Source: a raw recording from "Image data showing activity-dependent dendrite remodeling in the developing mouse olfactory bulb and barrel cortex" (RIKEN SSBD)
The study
Two-photon calcium imaging of the mouse olfactory bulb in the first postnatal week, when mitral cells prune their primary dendrites to a single glomerulus. Recordings are spontaneous or amyl acetate trials, in control or OSN-TeNT pups, whose olfactory sensory neurons express tetanus toxin light chain, a blocker of transmitter release.

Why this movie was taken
It is one of several amyl acetate trials in living P6 OSN-TeNT pups, and may be uneventful. GCaMP6f is in mitral/tufted cells (dendrites; glomerular layer inferred). Left: fluorescence, grey. Right: dF/F of the same field, black (0 or less) through purple and orange to pale yellow (0.3 or more), against a running 120 s median, which can hide slow changes. One plane, 509 x 509 µm; 465 frames, 1.288 s apart, each the mean of 3 scans, 0 to 599 s. Odour lasted some tens of seconds at an unrecorded time, so no event can be tied to it; the dilution is given inconsistently (1/1000 or 1 in 100). Wakefulness is not recorded. There is no motion or bleaching correction: movement and focus drift change both panels, and fine speckle is noise.

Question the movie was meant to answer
What calcium signals, if any, occur in mitral/tufted cells of an OSN-TeNT pup during an odour trial, and where and when?

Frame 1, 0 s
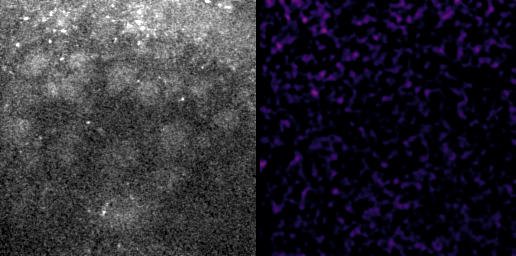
Mitral and tufted cells, the olfactory bulb's output neurons, are being filmed through the calcium sensor GCaMP6f in their dendrites. Olfactory sensory axons normally release glutamate onto dendritic tufts inside glomeruli; the tufts depolarise, calcium enters, and GCaMP6f brightens. Because each glomerulus gathers axons carrying one receptor type, an odour should light up particular glomeruli as units. At P6 many mitral cells are still pruning toward a single primary dendrite. In these pups tetanus toxin light chain in the sensory neurons cleaves the vesicle protein VAMP2, so odour should reach the tufts weakly or not at all. In other work, the neonatal bulb generates its own activity through glutamate passing between mitral and tufted dendrites, and from P3 this appears glomerulus by glomerulus, even with a nostril blocked (PMC11873734), so calcium events could persist without nose input. The trial can show what activity remains, but without an odour time it cannot assign a cause.

At the start the cells appear quiet. Hazy rounded patches, mostly 30 to 60 µm across and separated by darker tissue, are probably glomeruli filled with labelled dendrites; their brightness reflects sensor amount and resting calcium, not necessarily firing. The dF/F shows only scattered speckle at noise level, with no patch rising as a unit. The small bright points are unidentified, possibly autofluorescent debris or strongly labelled processes.

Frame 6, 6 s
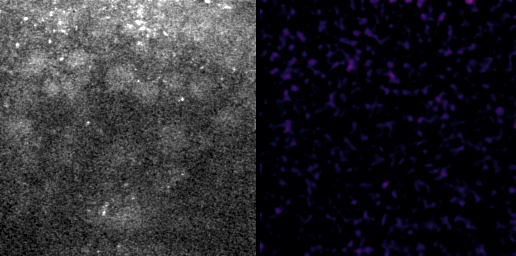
The mitral and tufted cells stay close to quiet over these six seconds. Each probable glomerulus keeps its resting brightness, and almost no dF/F speck holds its place from one frame to the next. The exception is a faint cluster at the lower edge of the dim central glomerulus, which reaches 5 to 6% dF/F from 3 to 5 s and is nearly gone at 6 s. A few dendrites there may have fired briefly, but the signal is barely above noise. A calcium rise shared by a tuft should be wider: many dendrites in the same glomerulus would brighten together, and a burst of firing would probably keep GCaMP6f bright for more than one 1.3 s frame.

This quiet does not mean the cells are silent. In cortical cell bodies filmed over a field of several hundred micrometres, GCaMP6f reported only about 15 to 20% of single spikes and 25 to 40% of spike pairs (PMC8060029), so averaging over each frame and over hazy, overlapping dendrites could bury such events in noise. Nor does it yet show that the toxin has blocked sensory input, because odour may not have been present and spontaneous events in the neonatal bulb can be separated by long pauses.

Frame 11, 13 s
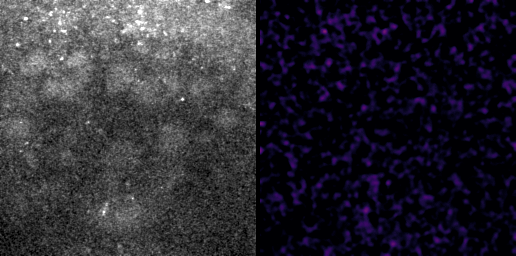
The mitral and tufted cells still show no calcium event that stands clear of the noise. Near the lowest probable glomerulus, dF/F is faintly clustered at 8 s and again at 13 s, but the two clusters do not match in position or fill the glomerulus, and nothing builds between them. A brief, weak dendritic calcium rise is possible, but noise explains it equally well.

The dF/F speckle is somewhat denser across the field than at 6 s. Dendrites in separate glomeruli could brighten together if the whole mitral cell network fired, but here the entire field brightens by only about 3%, dark tissue between glomeruli included, while the glomeruli move sideways by less than 1 µm. A small shift in focus depth or in the light collected is therefore likelier than firing, though the movie cannot tell these apart. A real event should be expected to follow a glomerulus or a dendrite and outlast such flicker.

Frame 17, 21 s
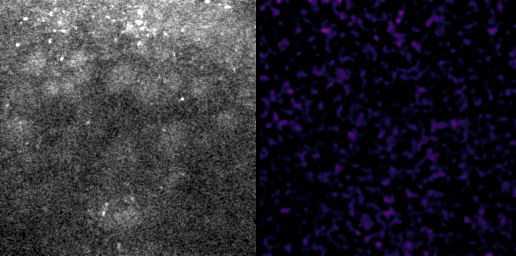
The mitral and tufted cells remain without a convincing calcium event. Around the paired glomeruli nearer the crowded bright points, dF/F clusters faintly at 15 s and a short streak appears at 19 s, but each is gone in the next frame and neither fills a glomerulus. A few dendrites could have fired briefly, yet a tuft driven by shared glutamate should brighten more widely and fade more slowly, so noise remains the simpler reading.

One speck does persist: it recurs in nearly every frame at about the same place, peaking at 17 s. It sits among the small bright points rather than in a glomerulus. A single process holding raised calcium is possible, but a bright, unidentified object shifting slightly through focus would also give a repeated, uneven signal.

The glomerular tufts therefore show neither odour-like activation nor a network burst so far, though weak firing could still go undetected.

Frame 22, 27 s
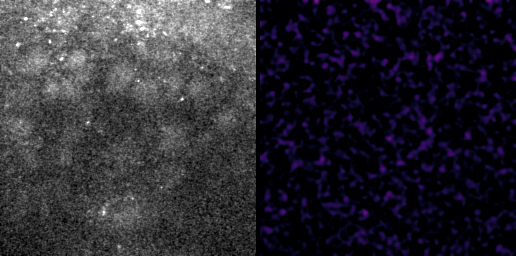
A small group of mitral or tufted dendrites may have produced the first candidate calcium event. Beside the paired glomeruli near the crowded bright points, dF/F clusters at 22 s, becomes stronger and more compact at 23 s, where it peaks near 12%, leaves a weak remnant at 25 s and is gone by 26 s. Unlike most earlier clusters, it holds its place across frames, and the quick rise with a fade over two to three seconds would suit a short burst of spikes reported by GCaMP6f.

The active patch is about 25 to 30 µm across and lies mostly between the glomeruli rather than filling one as shared glutamate should. Dendrites crossing between glomeruli could explain that. The rise runs against the rest of the field, which dims by about 2% from 22 to 25 s, so a general brightening cannot produce it. Local movement still could: a bright point at its edge also brightens and appears to shift by about 1 µm at 23 s, close to the precision of that reading.

No other glomerulus joins in, so there is no sign of a network burst or a broad odour response.

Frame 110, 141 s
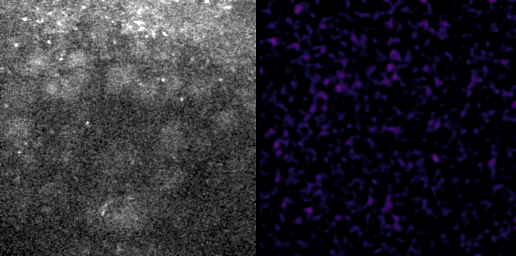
The mitral and tufted cells show no glomerular calcium event between 27 and 141 s. No probable glomerulus averages more than about 3.5% dF/F in any frame, and the highest values last a single frame. The same glomeruli remain in place, each keeping its brightness relative to its surroundings to within several per cent, so the tufts have stayed in view.

A curved dF/F streak beside the leftmost glomerulus at 117 s has gone by 120 s. A stronger spot at 124 s lies among the unidentified bright points, where small movements readily mimic calcium. At 141 s dF/F is somewhat denser around the upper glomeruli, but none fills as a unit.

Speckle thins across the field from 127 to 134 s and then returns, in glomeruli and dark tissue alike. The whole field dims by about 2% at that time without a sideways jump, so a change in focus depth or collected light is likelier than firing.

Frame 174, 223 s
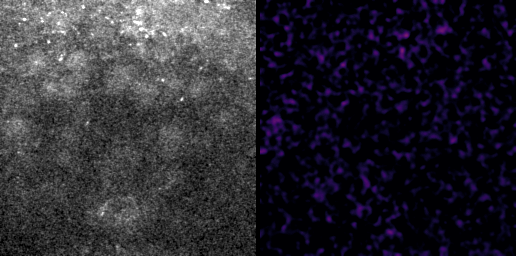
The mitral and tufted cells still show no strong glomerulus-wide calcium burst from 141 to 223 s, but weak rises overlap several probable glomeruli. At 142 s one of the upper-left pair averages nearly 4% dF/F for a single frame, with a neighbour near 3%. The longest rise comes at 217 to 219 s, when one upper-left glomerulus averages 3 to 4% in three consecutive frames, with a bit over half of its area involved; at 223 s the leftmost glomerulus reaches about 3% for one frame. Low-level firing shared within these tufts would fit that placement better than scattered noise.

The rises are small, however. At 217 to 219 s most of the field, dark tissue included, is also 2 to 4% brighter, and the upper central and right-hand glomeruli rise with it. A shift in focus depth through labelled dendrites could therefore produce the same pattern.

A patch with a brighter core near a dim lower-left glomerulus at 196 s is gone by 200 s. A few-micrometre spot reaches at least 30% dF/F beside the lowest glomerulus at 201 s, in one frame only. A strong dendritic burst would probably leave some signal in the next frame, so a passing fluorescent particle or a detector artefact is as likely.

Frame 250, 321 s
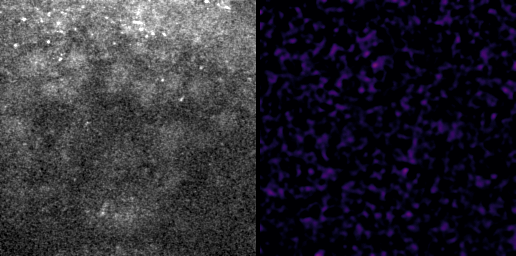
The mitral and tufted cells again show no glomerulus-wide calcium rise from 223 to 321 s. At 294 s weak dF/F clusters lie on an upper central glomerulus and between its neighbours, but they have faded by 298 s, when broader clusters appear elsewhere, partly in dark tissue. At 321 s two small clusters sit at and beyond the margin of that same central glomerulus. Brief firing in a few dendrites is possible, but the changing positions do not support the repeated low-level tuft firing suggested at 217 to 223 s.

The field itself changes more than any tuft: it dims by several per cent at 233 to 237, 259 to 269 and 288 to 291 s, in glomeruli and dark tissue alike and without a sideways jump, and dF/F nearly empties each time. A change in focus depth or collected light explains this more simply than a fall in calcium shared by every cell.

The glomeruli keep roughly the same fluorescence relative to their surroundings as at 223 s, so no large sustained calcium rise, which the running median could hide, separates these two times.

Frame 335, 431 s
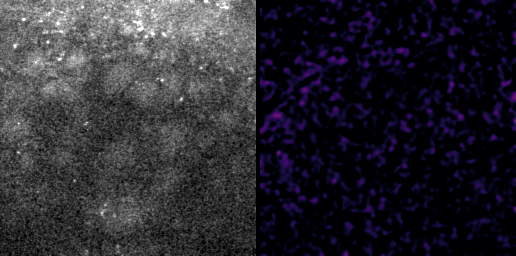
The mitral and tufted cells show no calcium rise that clearly fills a glomerulus from 321 to 431 s. At 324 to 327 s the leftmost glomerulus averages about 3% dF/F for three frames while the upper-left tissue beside it also brightens, so weak tuft firing is possible but not separable from the field. The broadest candidate comes at 431 s, when weak dF/F forms a diagonal band from the leftmost glomerulus toward the upper-left group, strongest at the upper part of the leftmost tuft. Dendrites firing together could do this, but the band crosses tissue between glomeruli, and fresh bright points appear beside that tuft at the same moment, so movement of labelled processes into focus is likelier. A compact spot at that glomerulus's margin at 425 s has no clear match at 427 s and lies apart from the later peak.

Small dF/F clusters fall within the upper central glomerulus at 404 and 411 s, but not clearly at 408 s, so repeated firing of a few dendrites is possible but unproven.

From about 422 to 428 s several glomeruli dim together by 3 to 6% relative to their surroundings and then recover, with their layout unchanged. That fits a brief focus shift rather than dendrite remodelling, and it adds to the doubt about the band that follows.

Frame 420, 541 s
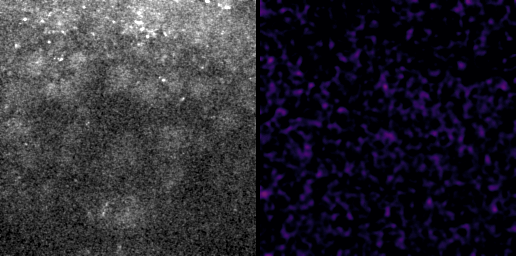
The mitral and tufted cells still show no rise that fills a glomerulus from 431 to 541 s, but one glomerulus gives a better-placed candidate than most earlier ones. At 536 to 537 s a glomerulus in the lower part of the upper-left group averages about 3% dF/F, with a compact cluster roughly half a glomerulus wide at 537 s; a smaller spot sits at that group's edge at 534 s, and neither remains clear at 541 s. Part of a tuft may have fired briefly, and GCaMP6f could fade that fast. However, the whole field dims by about 4% from 524 to 531 s and brightens again by 537 s, so returning focus could also produce the cluster.

A spot within the dim central glomerulus at 520 s coincides with new bright points there, suggesting a process moved into focus. A brighter, few-micrometre spot in dark tissue at 529 s, near 20% dF/F, lasts one frame and matches no dendrite or glomerulus, so it is not good evidence of firing.

The glomeruli keep the layout seen at 431 s. Silenced sensory input would fit this weak activity, but without an odour time it remains only one explanation.

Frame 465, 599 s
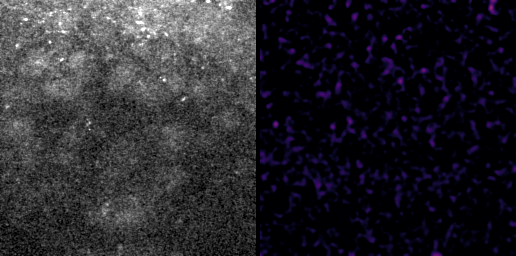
The mitral and tufted cells end the recording without a calcium rise that fills a clear glomerulus. At 564 s the leftmost glomerulus averages about 3% dF/F for one frame, but the whole field is brighter then. At 582 s a faint dF/F patch reaches about glomerular width, but it lies in dim tissue beside the leftmost glomerulus and is absent at 578 and 586 s. At 595 s a compact cluster overlaps the upper edge of an upper-left glomerulus, then is gone by 599 s. A few dendrites may have fired, but none of these stands well above the noise. Spots recur at the far upper-right edge at 578, 589 and 599 s beside unidentified bright points, as small movements would produce.

The glomeruli keep their layout, with a slow sideways drift of only about 4 µm over the whole recording, so tufts remained in view. This trial therefore offers only weak, local candidates. Toxin-silenced sensory axons would fit that, but so would sparse spontaneous firing, undetected spikes or an odour that these glomeruli do not detect; a control trial with known odour timing is needed.

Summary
Mitral and tufted cells receive glutamate from sensory axons in glomeruli, and firing or strong synaptic drive raises dendritic calcium, which GCaMP6f reports. In these pups tetanus toxin should silence the axons, although in other work the neonatal bulb generates glomerulus-specific activity through glutamate passing between its own dendrites (PMC11873734). Over 599 s the probable glomeruli kept their layout, drifting sideways by only about 4 µm, so the tufts stayed near focus. Across every frame, none of 15 glomeruli averaged above 4% dF/F. The candidates were weak and local. The clearest was a patch of dendrites, about 25 to 30 µm across, beside paired glomeruli at 22 to 25 s, which peaked near 12% while the rest of the field dimmed. Others were upper-left glomeruli at 142, 217 to 219 and 536 to 537 s, and the leftmost glomerulus at 223, 324 to 327 and 431 s. Several of these coincided with field-wide brightening of a few per cent, so focus or light changes remain a strong alternative. Glomerular brightness relative to surroundings varied by less than about 10% over tens of seconds, which argues against a large sustained rise.

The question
Partly. No calcium rise clearly fills a glomerulus, and no burst is shared across the field above noise and focus change. The same measure picks out clear events in other OSN-TeNT trials: two local dendritic events at about 476 and 483 s in another trial of this pup, several times larger than any glomerular rise here, and repeated, bright bursts across many glomeruli in another pup. This field's quiet is therefore not simply a failure to detect large events, nor a fixed result of the toxin. Weak candidates remain, the best at 22 to 25 s, and single spikes could be missed. The movie cannot show whether odour failed to activate the tufts or whether the toxin caused the quiet, because odour time and a control are missing.

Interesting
1. A small patch of dendrites beside the paired upper-left glomeruli brightens and fades over three seconds near 23 s, against a dimming field. Bulb-generated firing could do this without nose input. Confidence is low to moderate, since a bright point at its edge also changes. Finer imaging of single dendrites, then glutamate receptor block, would test it.

2. The whole field dims and recovers together, most deeply at 233 to 237, 259 to 269 and 288 to 291 s, in glomeruli and dark tissue alike and without sideways jumps. Changes in focus depth or collected light are likely; slow network or blood-volume changes are possible. A calcium-independent second label with body-movement recording would separate them.

3. Glomerulus-sized dendritic patches persist although sensory release should be blocked, suggesting that transmitter release is not needed to gather dendrites into them. In other work, pruning also proceeds normally in mice whose sensory neurons cannot respond to odour (PMC11873734). Confidence is moderate that they are glomeruli, low on the cause. Axon labelling, a check of toxin expression and single-cell tracing against controls would test it.

